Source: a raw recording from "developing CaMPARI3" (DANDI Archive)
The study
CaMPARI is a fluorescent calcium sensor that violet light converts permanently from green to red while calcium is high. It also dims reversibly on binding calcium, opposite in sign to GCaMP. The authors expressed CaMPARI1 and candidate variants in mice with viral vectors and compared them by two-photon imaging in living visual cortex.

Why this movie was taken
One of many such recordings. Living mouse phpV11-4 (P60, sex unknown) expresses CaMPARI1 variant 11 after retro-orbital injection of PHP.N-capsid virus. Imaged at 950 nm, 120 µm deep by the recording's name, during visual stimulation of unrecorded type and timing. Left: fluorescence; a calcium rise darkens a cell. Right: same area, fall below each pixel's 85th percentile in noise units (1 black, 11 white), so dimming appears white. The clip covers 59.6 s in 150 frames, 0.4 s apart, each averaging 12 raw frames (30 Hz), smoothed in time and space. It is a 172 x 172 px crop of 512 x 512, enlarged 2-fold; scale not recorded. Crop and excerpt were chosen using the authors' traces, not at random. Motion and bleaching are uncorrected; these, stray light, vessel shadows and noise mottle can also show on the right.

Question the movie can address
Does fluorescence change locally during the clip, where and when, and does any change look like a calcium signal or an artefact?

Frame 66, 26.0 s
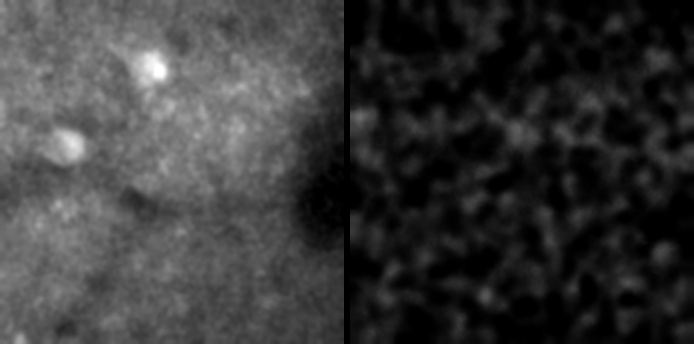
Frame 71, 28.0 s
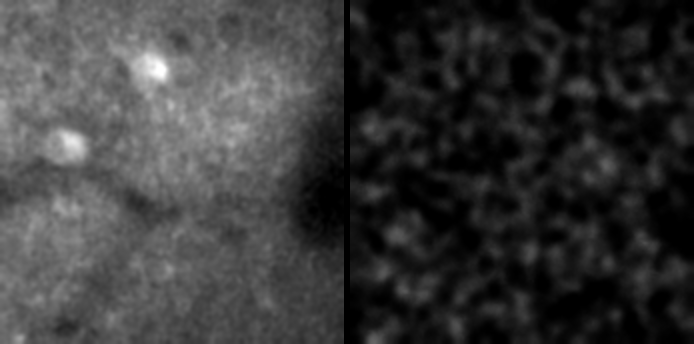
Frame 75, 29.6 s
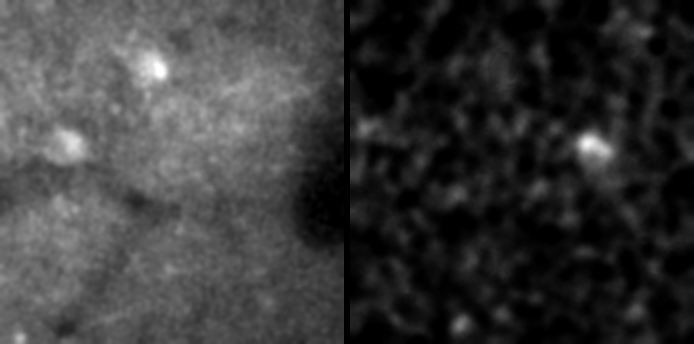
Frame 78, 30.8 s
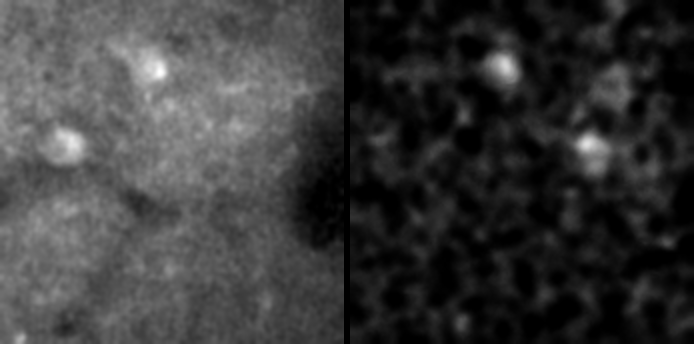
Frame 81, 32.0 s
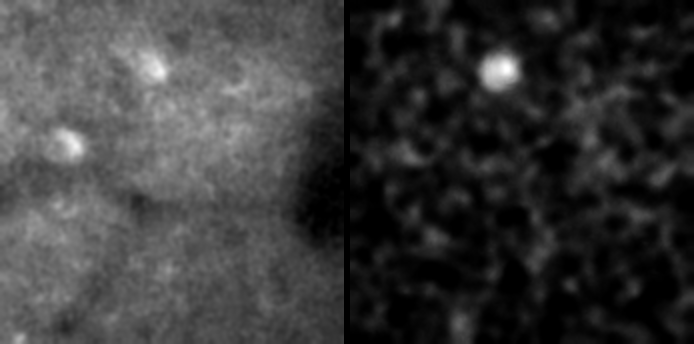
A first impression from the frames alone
A dimming event reveals a cell-like body with a process-like tail where raw fluorescence shows no distinct cell. Seen: a patch about the size of the upper cell's body dims from 28.8 s, peaks at 30.0-30.4 s at about 9% against its surroundings (per the notes) and is gone by 32.0 s. At 30.4 s, and more faintly at 30.8 s, a thin tail runs from it toward the region below the upper cell, and a lower lobe joins the body. Known: a sensor that dims with calcium needs a bright resting state, so a cell no brighter than the neuropil glow is hard to see before it fires. Inference: a weakly expressing neuron and the base of a dendrite probably had a calcium rise, with the process visible only through its activity. A local dendritic event or a small focus change is possible. Compact growth and reversal in one place, out of step with the upper cell, favour calcium.

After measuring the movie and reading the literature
Hidden cell-like patch briefly darkens, probably calcium
In mouse visual cortex, one small patch that barely stands out from the background glow darkened by about 12% for two seconds, most likely because an inconspicuous neuron or thick neurite had a brief calcium rise, while the suggested thin "tail" is only weakly supported.

Tests that could not be run come first: axial movement, a structural stack or red image, stimulus timing and the other 9 minutes of the recording are not available. So whether this is a cell is inferred.

CaMPARI dims when calcium rises, so a neuron no brighter than its surroundings should be hard to see at rest and show as a dark shape when it fires. The first reader proposed such a case between the upper bright cell and the large vessel.

The dimming is real, as one event in 60 s. A compact patch begins to dim at 29.2 s, is lowest at 30.0 s (-12.5%) and recovers by about 32 s; z is -7, against -2.3 for the worst other moment there. One threshold applied to all six movies finds this cluster, one in rec_15978786, and no brightening cluster anywhere. Shifts never exceed 0.15 px; nearby puncta and the left cell stay flat. The rest of the field predicts some of the spot's slow wander (R2 0.54, which speaks for some shared movement) but not the event, which keeps -11.7%. The upper cell starts about a second later and is uncorrelated outside the event.

Three details change. The patch is 10-12 px wide, smaller than the upper cell's 18 px. It is a faint spot at rest, in the top tenth of neuropil brightness, so inconspicuous rather than invisible. The tail is only suggestive: it beats random positions, but the same place matches it at other times in 2-11% of tests, and it fails when all directions are searched. Two lobes are better supported, each beating 1,568 random positions and 43 other times. The lower one seems to lag, but smoothing and field correction leave that uncertain.

Repeats are fewer than they look. A branched shape in rec_15978786 passes the common threshold; a ring-like one in rec_15978759, on a faintly visible body, is seen by eye but fails it. That is 1 of 5 strictly.

Calcium in a neuronal structure is the best explanation, about 80%, shared almost evenly between an off-centre soma and a thick neurite. Focus change and a passing dark object remain at 7-8% each. Averaging and smoothing could thicken or join lobes but would not make a 1.6 s dip from one frame; the excerpt was chosen for dips, so frequency means nothing.

The nearest paper opened, PMC9871923, reports a median peak response of -0.105 for CaMPARI1 in V1 at 950 nm, so the amplitude is ordinary. What remains new is one example, expected from the sensor's sign.

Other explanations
1. Local dendritic or trunk calcium event, no soma in plane, about 36% (included in the 80%). For: core smaller than the upper cell, elongated 8 x 12 px, lobes, possible tail. Against: about 20 px total extent.
2. Focus change or tissue motion, about 7%. For: axial movement not measured; field brightness wanders; R2 0.54 for baseline wander. Against: rigid shifts <=0.15 px, puncta and left cell flat, gradient and blur templates explain 14% of the patch, field components predict +0.7 to -1.0% where -9 to -12.5% is seen.
3. Passing dark object or vessel event, about 8%. For: a large vessel is near and a weak dip at its edge (107,139) occurs in the same frames. Against: the site is brighter than the neuropil at rest and the dip stays in place for 2-3 s. No vessel label exists to test it.
4. Other, about 5%, including noise: under 1% for the core, about 40% for the tail.
5. Spill-over from the upper cell: excluded in practice. It starts 0.8-1.2 s later, stays dim, and correlates at -0.03 outside the event. A common drive is possible but is one coincidence.

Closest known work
Nearest: PMC9871923 (opened, passages read). CaMPARI1 against CaMPARI2 dynamic recording in mouse V1, 950 nm, 30 Hz, about 300 um field; a negative indicator, median peak response -0.105; cell bodies segmented semi-automatically. Same: sensor family, area, wavelength, sign, amplitude. Differs: population of segmented cells, local AAV; the passages read do not discuss structures visible only by dimming. Left as new: one example of that, with lobes; not a new principle.
PMC6202339 (opened, passages read): CaMPARI2, with slow CaMPARI1 kinetics, in mouse V1; the passages read show no such event.
PMC11466818 (opened, one passage returned): an indicator with another mechanism; nothing relevant found.
Not opened, abstracts only: PMC5871355 and PMC5823956, separating cell activity from background or neuropil, not CaMPARI; PMC6974354, trunk and tuft calcium transients in V1 layer 5 cells with GCaMP6s, relevant to rival 1.

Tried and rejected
First registration script failed on an argument and was rerun. Motion and blur template: weak fit. Ring at frames 78-79: visible by eye, radial profile not convincing. Third patch (46,137): -2.5%, as at other times. Bottom spot (162,56), z -3.1, near the crop edge. Tail: mixed; the all-angle test was also weak on visible branches in other movies (p 0.05-0.32), and right-panel strips near the core partly include its blurred edge. Second repeat, rec_15978759: failed the common threshold, so the count was cut from 2 of 5 to 1 of 5.
PROCESSING: 12-frame averaging and 0.4 s smoothing widen timing, so sub-second order is soft; the dip stays below half depth for 4 frames (about 1.6 s), longer than smoothing a single frame would give. Spatial smoothing of 1-3 raw px rounds outlines and may thicken or join lobes and tail. Excerpting for a dip biases how often such events appear but does not create one. Grey-level inversion is approximate (8 bit, video-compressed).

